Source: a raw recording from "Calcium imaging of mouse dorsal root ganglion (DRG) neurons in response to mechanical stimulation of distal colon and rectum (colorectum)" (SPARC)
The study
Colorectum, spinal nerves and DRGs are kept alive and connected ex vivo in warm Krebs solution. The authors apply mechanical and chemical stimuli to the colorectum to learn which sensory neurons respond and in which ganglia they lie.

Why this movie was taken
It is one of many recordings, here the T12 ganglion of a male mouse, 23 weeks, zymosan group. VGLUT2 sensory neurons express GCaMP6f (brighter when calcium rises); widefield. The file name suggests graded distension (15 to 60 mmHg); onset times are not recorded. Only a small share of a ganglion's neurons serve the colon. Top: fluorescence as deposited, reduced in size. Bottom: same field, aligned, each spot's rise over baseline relative to its surroundings (black none, white 4%), lightly smoothed; it hides field-wide changes, and focus shifts, movement or debris can light it up. Rings or crescents there when tissue shifts are probably dust. 175 frames over about 35 s (timed from this mouse's other recordings), one in 12 kept, so brief events can be missed. Scale not recorded. Not chosen for its content; may be uneventful.

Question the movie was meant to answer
Do any neurons in this ganglion change their calcium signal during the recording, and if so where and when?

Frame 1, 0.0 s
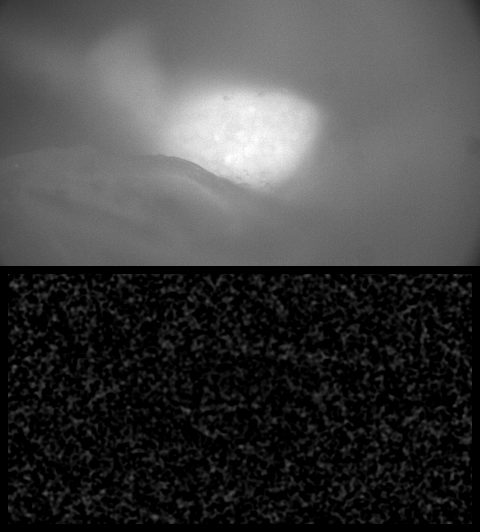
The T12 ganglion holds the cell bodies of sensory neurons whose axons split, one branch running to the periphery and the other into the spinal cord. The few that serve the colorectum have endings in the gut wall. Stretch opens mechanically gated channels there, and spikes travel along the nerve to the soma, where voltage-gated calcium channels open and GCaMP6f brightens within a fraction of a second, then fades over about a second as calcium is pumped out. Graded distension, if it is applied here, would test which somata are reached and at what pressure. In other work, inflammation can lower these thresholds; zymosan may have done so in this mouse.

At the start the ganglion looks quiet. Its packed VGLUT2 neurons give it a strong resting glow, with a few brighter, soma-sized spots that probably reflect more indicator, higher resting calcium or a shallower position, not firing. The dim band leaving one side is probably nerve or root out of focus, and a fold of neighbouring tissue overlaps the ganglion's edge. No neuron stands above its surroundings in the rise map, which shows only fine noise inside and outside the ganglion. Calcium shared evenly by all the neurons would not show there.

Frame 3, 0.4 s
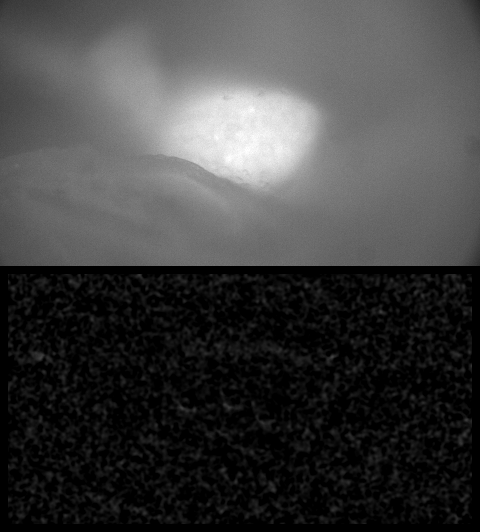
The ganglion's neurons still show no convincing calcium response. Over these 0.4 s its brighter somata keep their places and relative brightness, and none develops the compact, filled rise expected when spikes open calcium channels in a cell body.

The rise map does pick up a few faint marks, but they fit dust better than firing. Two or three thin crescents within the ganglion have a similar curve and orientation, a weak band follows its upper margin, and a small patch lies well outside it, where there are no ganglion somata. Separate neurons would not be expected to brighten as matching arcs, whereas the edges of fixed dust would. The tissue itself does not shift in this interval, so the arcs probably show only where the ganglion sits relative to the baseline image. Nothing suggests that distension has begun. A very weak response beneath these marks cannot be excluded.

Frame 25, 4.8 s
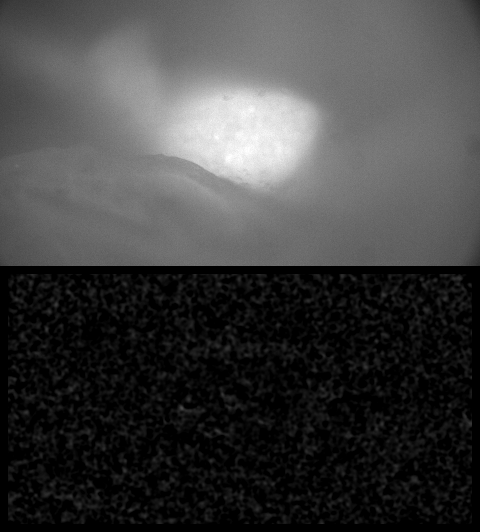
The T12 neurons remain without a detectable calcium response through 4.8 s. The ganglion's brighter somata keep their places and relative brightness, and no cell body fills in with a rise and then decays, as it would if a burst of spikes had let calcium in.

The thin arcs inside the ganglion stay in the same places for most of this interval and flicker a little, while the patch outside it is already gone. A single brief burst should have faded within a second or two, so persistence argues against one. Sustained firing could hold calcium up, but it should brighten the whole soma rather than a rim. The ganglion keeps the same position throughout, so the arcs are best read as dust seen with the tissue at rest, and this stretch serves as an unstimulated-looking baseline. If distension has begun, it has neither moved the ganglion nor visibly recruited neurons here; low-frequency firing, deeper cells or brief events between the sampled frames could still be missed.

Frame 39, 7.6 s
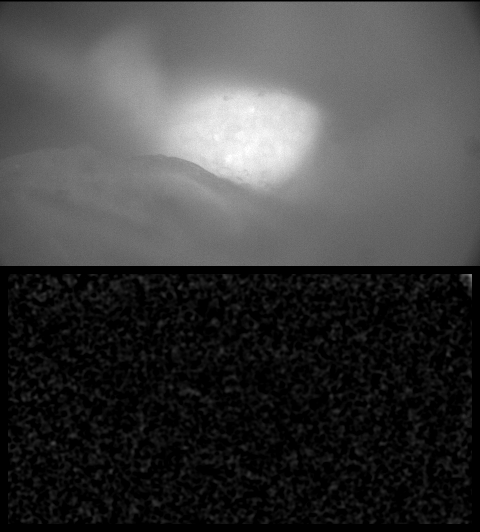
The T12 neurons stay silent as far as this recording can tell, but their ganglion is shifted for the first time. No soma brightens and decays, and the brighter cell bodies keep their places and relative brightness.

The thin arcs are last clear at about 5.2 s, weak at 5.8 s and lost in the noise by 6.2 s. At 6.2 s the preparation moves abruptly, by only about a sixth of a soma's width, and it is still held there at 7.6 s. A rise at the far corner of the field, where there is no ganglion, goes with it; that corner is shaded by the optics, so realigning a moved preparation would brighten it without any calcium change.

A sudden shift that is then held suits a pull through the attached nerves as the gut fills; in this preparation, pressure has been applied as valve-controlled steps of about 5 s (PMC6513768). A knock or a change in bath flow would also do it. If this is a first, gentle distension, no neuron here visibly answers it.

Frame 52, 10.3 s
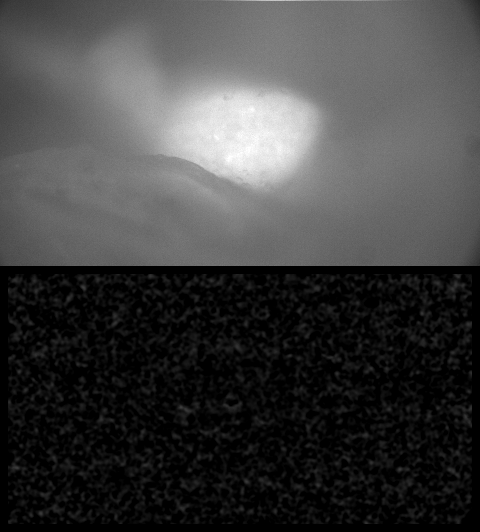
The T12 neurons still give no detectable calcium response. The ganglion's brighter somata keep their places and relative brightness, and none fills in and then decays as a firing cell body should.

A faint ring near one end of the ganglion at 9.5 s and another, more central, at 10.3 s are hollow, barely above the noise, and matched by a similar ring outside the ganglion. They are therefore noise or dust edges rather than neurons.

The preparation stays slightly displaced until about 9.7 s and is back at rest by 9.9 s, when the corner rise has gone and the shaded corner and edge spot are back in view beside a ganglion that stays put in the aligned images. The displacement therefore lasted about 3.7 s, with an abrupt start and a prompt end. That square shape is more like a stimulus switched on and off than free swaying, and a low-pressure step in the gut is a plausible cause. No neuron here visibly reports it, either while it lasts or as it ends.

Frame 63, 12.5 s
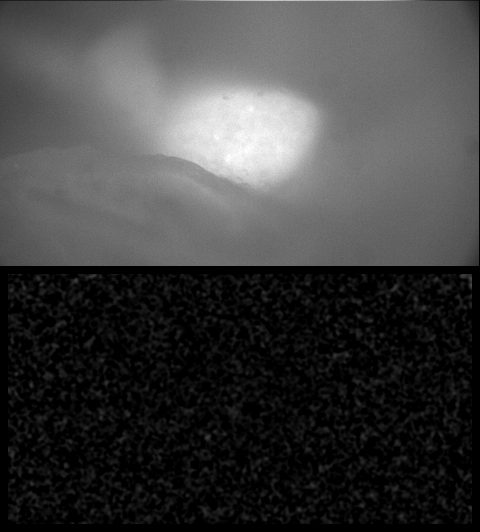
The T12 neurons still give no convincing calcium response; the arcs that come and go here follow the position of the tissue. From 10.3 s several thin, similarly curved arcs build up together within the ganglion, are clearest at about 11.1 to 11.3 s, weaken by 12.1 s and are gone at 12.5 s. That time course alone could pass for a burst of firing, but no soma fills in, and a streak well outside the ganglion, where there are no somata, rises and fades with them. The arcs belong to the rest position, where they were also seen in the first five seconds, so the central ring at 10.3 s was their start.

At 12.5 s the ganglion is displaced again, as the arcs vanish, the far corner begins to brighten and the dark spot at the field's edge slips out of view. This second shift starts 6.3 s after the first and in the same direction. Regular timing would suit a programmed series of gut pressures better than bath flow, but two onsets are few, and no pressure is recorded.

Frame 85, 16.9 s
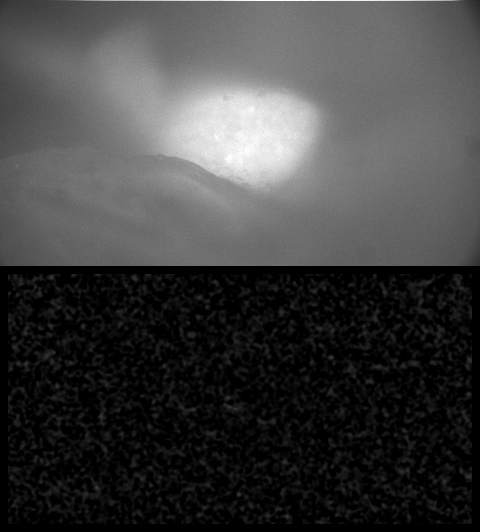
The T12 neurons still show no convincing calcium response: no soma fills in and decays, and the brighter cell bodies keep their places and relative brightness. If the gut is being stretched, any spikes arriving here are too few, too brief or too deep to register.

The nearest thing to a candidate is a faint, flat streak inside the ganglion's nerve-side end from about 13.9 to 16.1 s, with a weaker one near the centre. The marks are slivers rather than filled somata, and they last only while the ganglion is displaced. By 16.9 s the ganglion is back at rest, the shaded corner and edge spot are in view, and faint arcs lie slightly to one side of where the streaks were. Light and dark edges of fixed dust would trade places like this when the tissue moves back; neurons would not.

This second displacement is held for about 4.4 s and is slightly larger than the first. Two square, held shifts in the same direction, with the second larger, make a graded series of gut pressures a better explanation than swaying, although the pressure itself is not seen.

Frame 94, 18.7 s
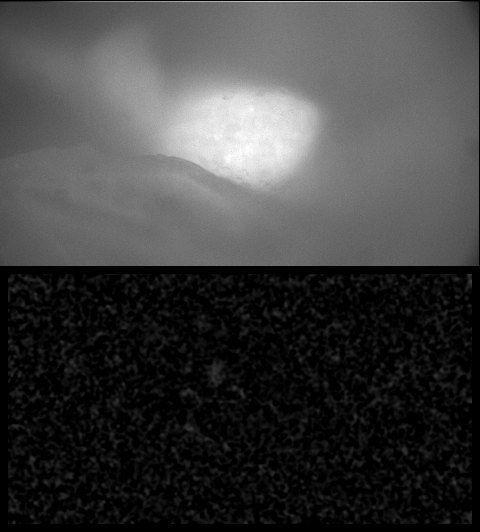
One T12 neuron may now be starting to respond, the best candidate so far. By 18.5 s a compact, filled patch brightens in the ganglion's upper, nerve-side part, and it is still there and slightly clearer at 18.7 s. It fills an area instead of tracing a rim and lies apart from the arcs, as expected if spikes were opening calcium channels in a soma and raising GCaMP6f. Its soft outline could mean a cell slightly below the focal plane, or several close together.

The arcs are back by 17.3 s, while the ganglion is at rest, stay clear until 18.1 s and fade as the patch appears. At 18.7 s the ganglion is displaced for a third time, 6.2 s after the second onset, so the patch arises within a few tenths of a second of this shift. If the shift is a pull from the filling gut, firing would be expected at just this moment; a focus change or displaced shading would also appear then. It is faint and seen in only two frames. Persistence in place after the tissue returns to rest would favour firing.

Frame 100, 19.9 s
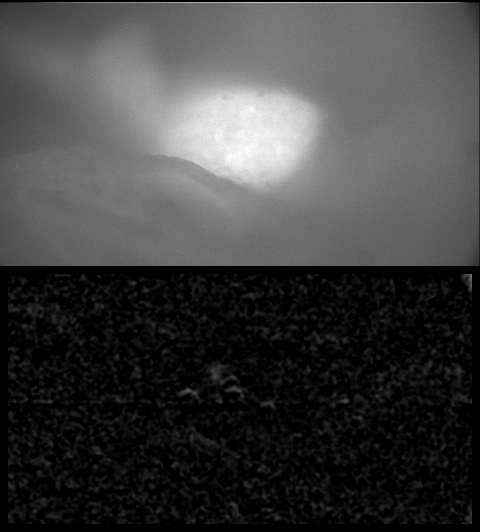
The candidate T12 neuron keeps its raised signal, which strengthens the case for firing. The patch in the ganglion's upper, nerve-side part is clear at about 18.9 to 19.3 s and is still there, perhaps slightly weaker, at 19.9 s. A single brief burst should have largely faded within this 1.4 s, so if this is calcium, repeated spikes are probably still letting it in. The patch is broader and softer than the sharp somata, which fits a cell below focus or a small group. It is also weak, about 1% above its surroundings.

The ganglion remains displaced, further than in either earlier shift, and dust arcs of opposite curvature sharpen from 18.9 s while the far corner brightens. The patch arose as the earlier arcs faded and stays filled and in place as these appear, unlike a dust edge, and nothing like it accompanied the two smaller displacements. A response beginning only when the gut is pulled harder would suit a high-threshold stretch afferent, but displaced shading or a focus change that also grows with the shift remains possible.

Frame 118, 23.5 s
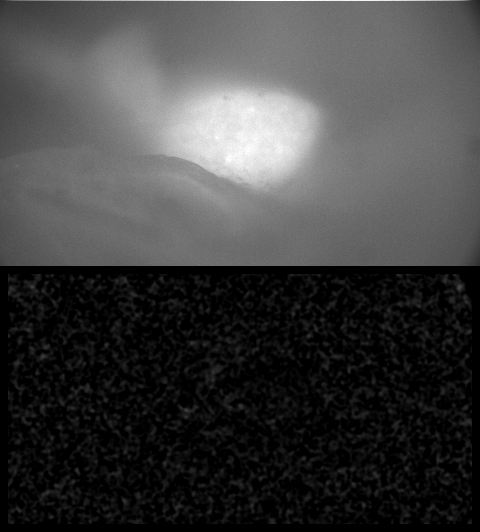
The candidate T12 neuron is losing its signal, and the way it does so favours calcium over movement. The soft patch stays in place with small fluctuations, starts to weaken at about 22.7 s, and is roughly half as strong at 23.5 s, when it is faint but still present. Repeated spikes that become sparser, leaving calcium to be cleared, could produce this.

The dust arcs and the corner rise also hold from 19.9 to 22.9 s, but they are gone by 23.5 s, when the ganglion has come back to rest. A straight line crossing tissue inside and outside the ganglion vanishes too, which points to a fixed camera or optical pattern. The patch does not vanish with them, so displaced shading can explain only part of it; a slow focus drift remains possible.

This third displacement grew to about half a soma's width and lasted about 4.6 s, close to the 5 s pressure steps used in this preparation (PMC6513768). A third, stronger distension is therefore the likely cause, and the patch probably marks one or more deep neurons firing during it.

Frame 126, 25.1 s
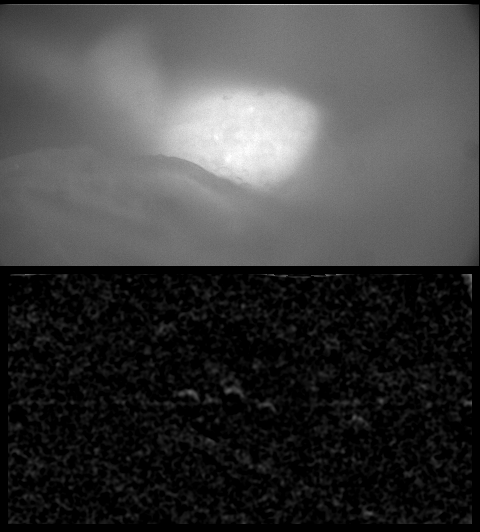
One T12 neuron fires briefly, the clearest response so far. A compact, filled, soma-sized spot in the ganglion's upper middle is faint at 23.7 s, brightest at 24.1 s, down by about half at 24.5 to 24.7 s, nearly gone at 24.9 s and absent, apart from a trace, at 25.1 s. A short burst opening somatic calcium channels, then calcium clearance, would give this quick rise and fall. The rise is about 3.5% over its surroundings, perhaps because glow from neighbouring neurons dilutes it.

Movement is a poor explanation: the ganglion is at rest throughout the rise and fall, the spot is about four soma widths from the nearest dust arc, and nothing appeared there in earlier rests at the same position. The softer nerve-side patch also persists at rest, at about half strength, which supports it as a deeper neuron or group.

At 25.1 s a fourth, larger displacement flips the arcs. The spot began a few tenths of a second after the third one ended, so an off-response as the gut empties is possible, but so is spontaneous firing; nothing here identifies the neuron as colonic.

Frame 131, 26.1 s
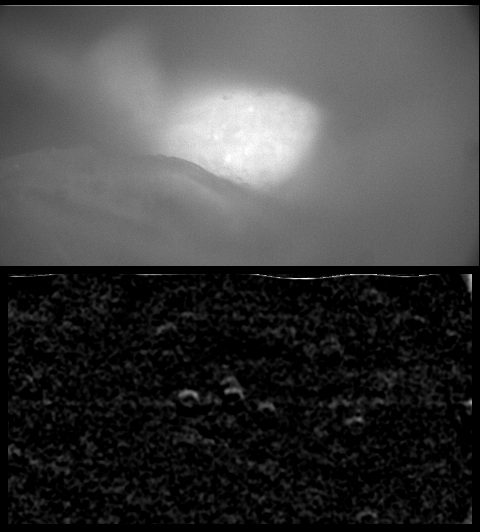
The T12 neurons give no new convincing calcium response, and the neuron that fired near 24.1 s shows no second burst. No further compact, filled soma lights up, and the ganglion's brighter cell bodies keep their places and relative brightness. The softer nerve-side patch keeps fading and is close to the noise by 26.1 s, although the ganglion is now pulled further than when it was bright.

The preparation is held in its fourth and largest displacement. Three arcs in the ganglion sharpen by 25.5 s and then hold, while a matching arc beyond its far end, where there are no somata, curls into a partial ring. The straight line and the corner rise persist, and the alignment border widens until 26.1 s. A second, softer arc stacks above the central one; it grows with the others and does not decay, so it too fits dust.

This displacement began 6.4 s after the third. Four onsets at such regular intervals, with growing size, fit the published series of 15, 30, 45 and 60 mmHg steps (PMC6513768). If so, the strongest stretch has not so far revived the patch or the brief neuron.

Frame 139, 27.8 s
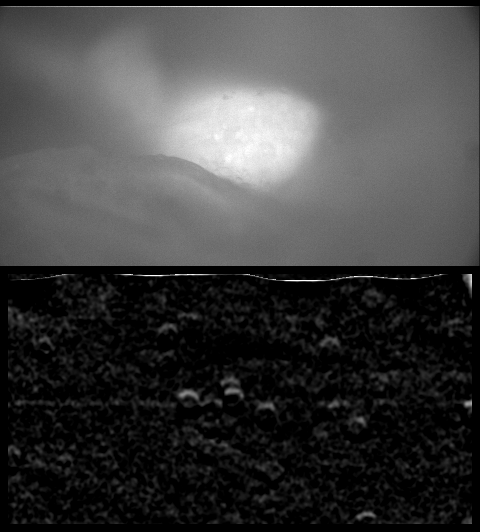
The T12 neurons show no new convincing calcium response; the preparation is still held away from its starting position, and has shifted slightly further, to about one soma's width. No soma fills in and decays, and the brighter cell bodies keep their places and relative brightness. The soft nerve-side patch is no longer distinguishable. The arcs within the ganglion persist for the full 1.7 s, while similar arcs become clear outside it from about 26.8 s, beyond both ends, where there are no somata. Their shared curvature and hollow undersides fit displaced dust, not sustained firing. Faint speckle along the neighbouring fold may mean that it is sliding slightly against the ganglion.

The softer mark above the central arc also persists, as dust should. It lies about four soma widths from the spot that flashed at 24.1 s, so it gives no reason to doubt that burst. A sustained pull through the nerves from the distended gut is the likeliest reason the ganglion is held here. If this is the highest pressure step, any stretch-sensitive colonic neurons in view are not responding strongly enough to be seen.

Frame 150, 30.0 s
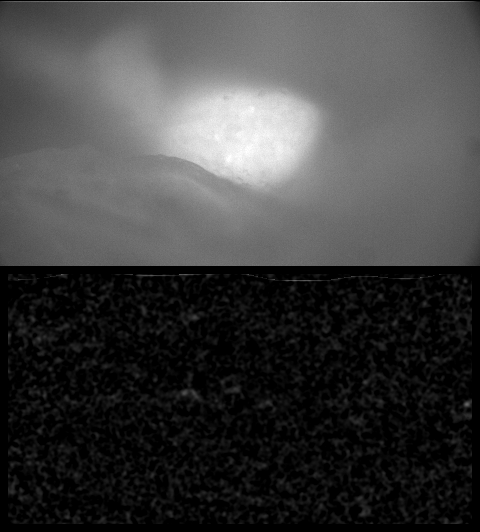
The T12 neurons show no new convincing calcium response; instead, the preparation springs back to its rest position. From 27.8 to 29.6 s the arcs within and beyond the ganglion hold with only small flicker, and no soma fills in and decays. By 30.0 s they have collapsed together, along with the corner rise and the straight line, the alignment border has narrowed, and only faint traces of the arcs remain in the ganglion. GCaMP6f needs longer to fade after sustained firing, so a drop within 0.4 s, shared by places without somata, is movement and not the end of firing. The softer mark above the central arc drops too, confirming that it behaves like dust.

The displacement lasted about 4.8 s, close to the 5 s used for pressure steps in this preparation (PMC6513768), and it ends as sharply as the earlier ones. It is therefore probably the elastic recoil of the ganglion as the last and strongest distension of the gut is released, although the pressure itself is not recorded. No neuron visibly answered that step.

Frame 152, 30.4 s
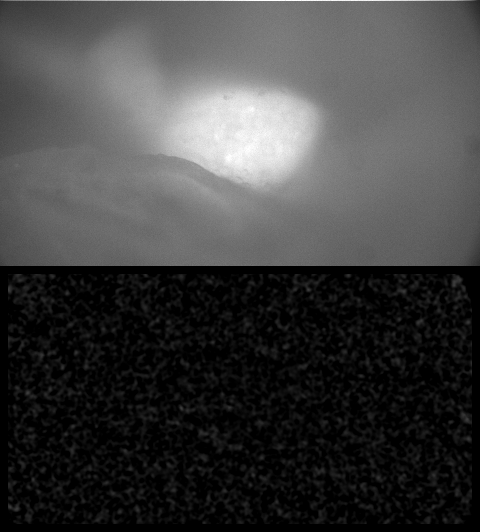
The T12 neurons are back at a quiet baseline, with no cell body showing a calcium rise. The faint arc traces left inside the ganglion at 30.0 s are gone by 30.2 s and do not return at 30.4 s, when the rise map holds only the fine noise seen at the start, while the brighter somata keep their places and relative brightness.

This clean return is informative. If neurons had been firing steadily beneath the arcs, calcium clearance should have left some filled somata fading over roughly a second. None is visible, so strong firing late in the displaced period is unlikely, though weak or deep responses could be missed.

The preparation finishes its recoil by 30.2 s and holds still, within a small fraction of a soma's width of where it rested between the earlier displacements. The probable end of gut distension therefore triggers no detectable off-response so far; the brief burst that followed the previous release is not repeated.

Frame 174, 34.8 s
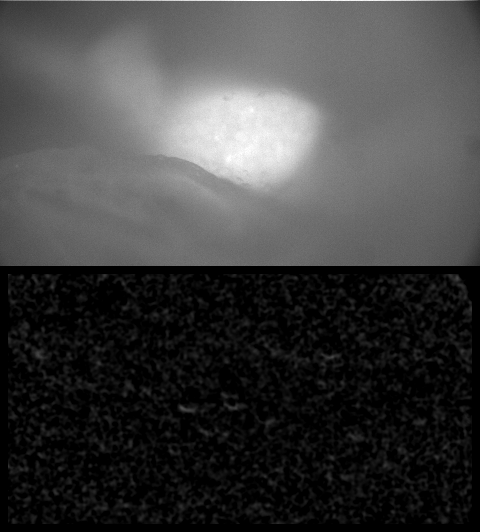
The T12 neurons remain without a detectable calcium response to the end of this stretch, and the release of the earlier pull is followed by no delayed firing. No soma fills in and decays, and the brighter cell bodies keep their places and relative brightness.

Two thin arcs return inside the ganglion by 31.2 s and flicker in place through 34.8 s, with fainter ones joining at times. They are cupped the opposite way to the arcs of the long displacement, and they match those seen whenever the ganglion was at rest, so they are dust edges in the rest position. The ganglion itself does not move after 30.2 s, and no fifth displacement follows.

The neuron that fired near 24.1 s stays dark here, and the soft nerve-side patch does not come back. Together with the quiet minutes-free stretch before the first displacement, this leaves few neurons to assign to the gut. The silence does not show that T12 lacks colonic neurons: weak, deep or brief responses could be missed, and another focal plane might hold other responders.

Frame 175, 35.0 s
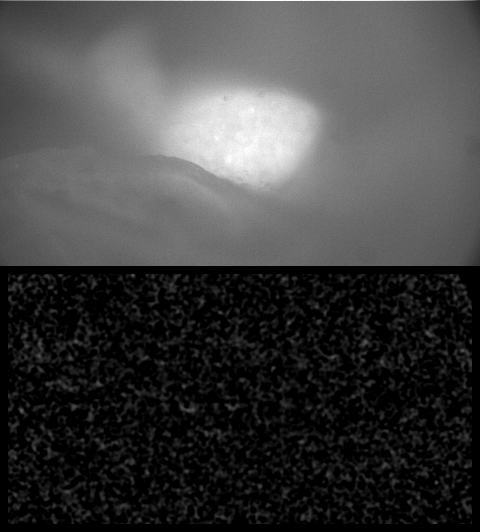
The T12 neurons end the recording without a detectable calcium response. Over this last 0.2 s no soma fills in, and the brighter cell bodies keep their places and relative brightness. The speckle becomes coarser across the whole rise map, as strongly where there are no somata as inside the ganglion, so it is image noise and not scattered firing. The two arcs in the ganglion shrink to traces barely above that noise; the tissue has not moved, so the noise is probably hiding them.

Across the 35 s, one neuron in the ganglion's upper middle fires briefly, peaking near 24.1 s, and a softer nerve-side patch, from about 18.5 to 26 s, is probably a deeper neuron or group. Most other marks fit dust as the ganglion is displaced four times, probably by stepped gut distension. The ganglion's overall glow shows no rise during those steps, dipping by less than 1%, so there is no sign of a widespread response shared by the neurons. Weak, deep or brief firing would still escape this view.

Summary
The T12 ganglion holds sensory-neuron cell bodies. When spikes from the periphery reach a soma, calcium channels open and GCaMP6f brightens, then fades as calcium is cleared. Most neurons in view do not do this detectably in these 35 s.

One does. A compact, soma-sized spot in the upper middle appears at 23.7 s, peaks near 24.1 s at about 3.5% above its surroundings, and is almost gone by 25.1 s, while the ganglion is at rest. The same cell position lights up late in this ganglion's mucosal-shear recording, which confirms it as a real, repeatable source. A softer patch, upper and nerve-side, rises at about 18.5 s, weakens from 22.7 s and is gone by about 26.5 s. It outlasts the displacement it began with, so it is probably a deeper neuron or group.

The ganglion is displaced four times, at 6.2 to 9.7, 12.5 to 16.7, 18.7 to 23.3 and 25.1 to 30.0 s. The shifts grow from about a sixth to one soma width. Published distension in this preparation used 5 s steps of 15, 30, 45 and 60 mmHg (PMC6513768), and another distension recording from this mouse moves in four growing steps while its shear recordings do not. The shifts therefore probably mark the pressure steps.

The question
Yes. One neuron in the ganglion's upper middle changes its calcium signal between about 23.7 and 24.9 s, with high confidence. The nerve-side patch at about 18.5 to 26 s is a probable second response, with moderate confidence because part of its brightness follows the movement. The brief neuron fires 0.2 to 0.4 s after the third shift ends, between the probable pressure steps; an off-response and spontaneous firing both remain possible. The patch rises with the third shift but not with the larger fourth, so it is not a simple graded stretch response. The arcs, clearest at 27.8 s, also occur where there are no somata and are dust. Weak, deep or brief responses could be missed, and colonic input is neither shown nor excluded.

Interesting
1. The ganglion's own movement probably reports the stimulus: four shifts, 6.2 to 6.4 s apart and increasing in size (7.6, 12.5, 19.9 and 27.8 s lie within them). The movement is certain, its cause likely. Record gut pressure with the images, or repeat with the nerve slackened; the shifts should follow the first and vanish with the second.

2. The neuron at 24.1 s fires just after a release and again in another recording. In inflamed mice, spontaneous calcium transients have been seen in other ganglia (PMC11017743). Repeat the steps many times, with and without blocking nerve conduction: a colonic off-response would stay locked to release, spontaneous firing would not.

3. The nerve-side patch begins with the third shift and outlasts it, yet ignores the fourth. It may be a deep neuron that adapts or is desensitised, or firing unrelated to the gut. Focus one cell layer deeper and vary the order of pressures, with a calcium-insensitive reference dye to remove shading and focus changes.

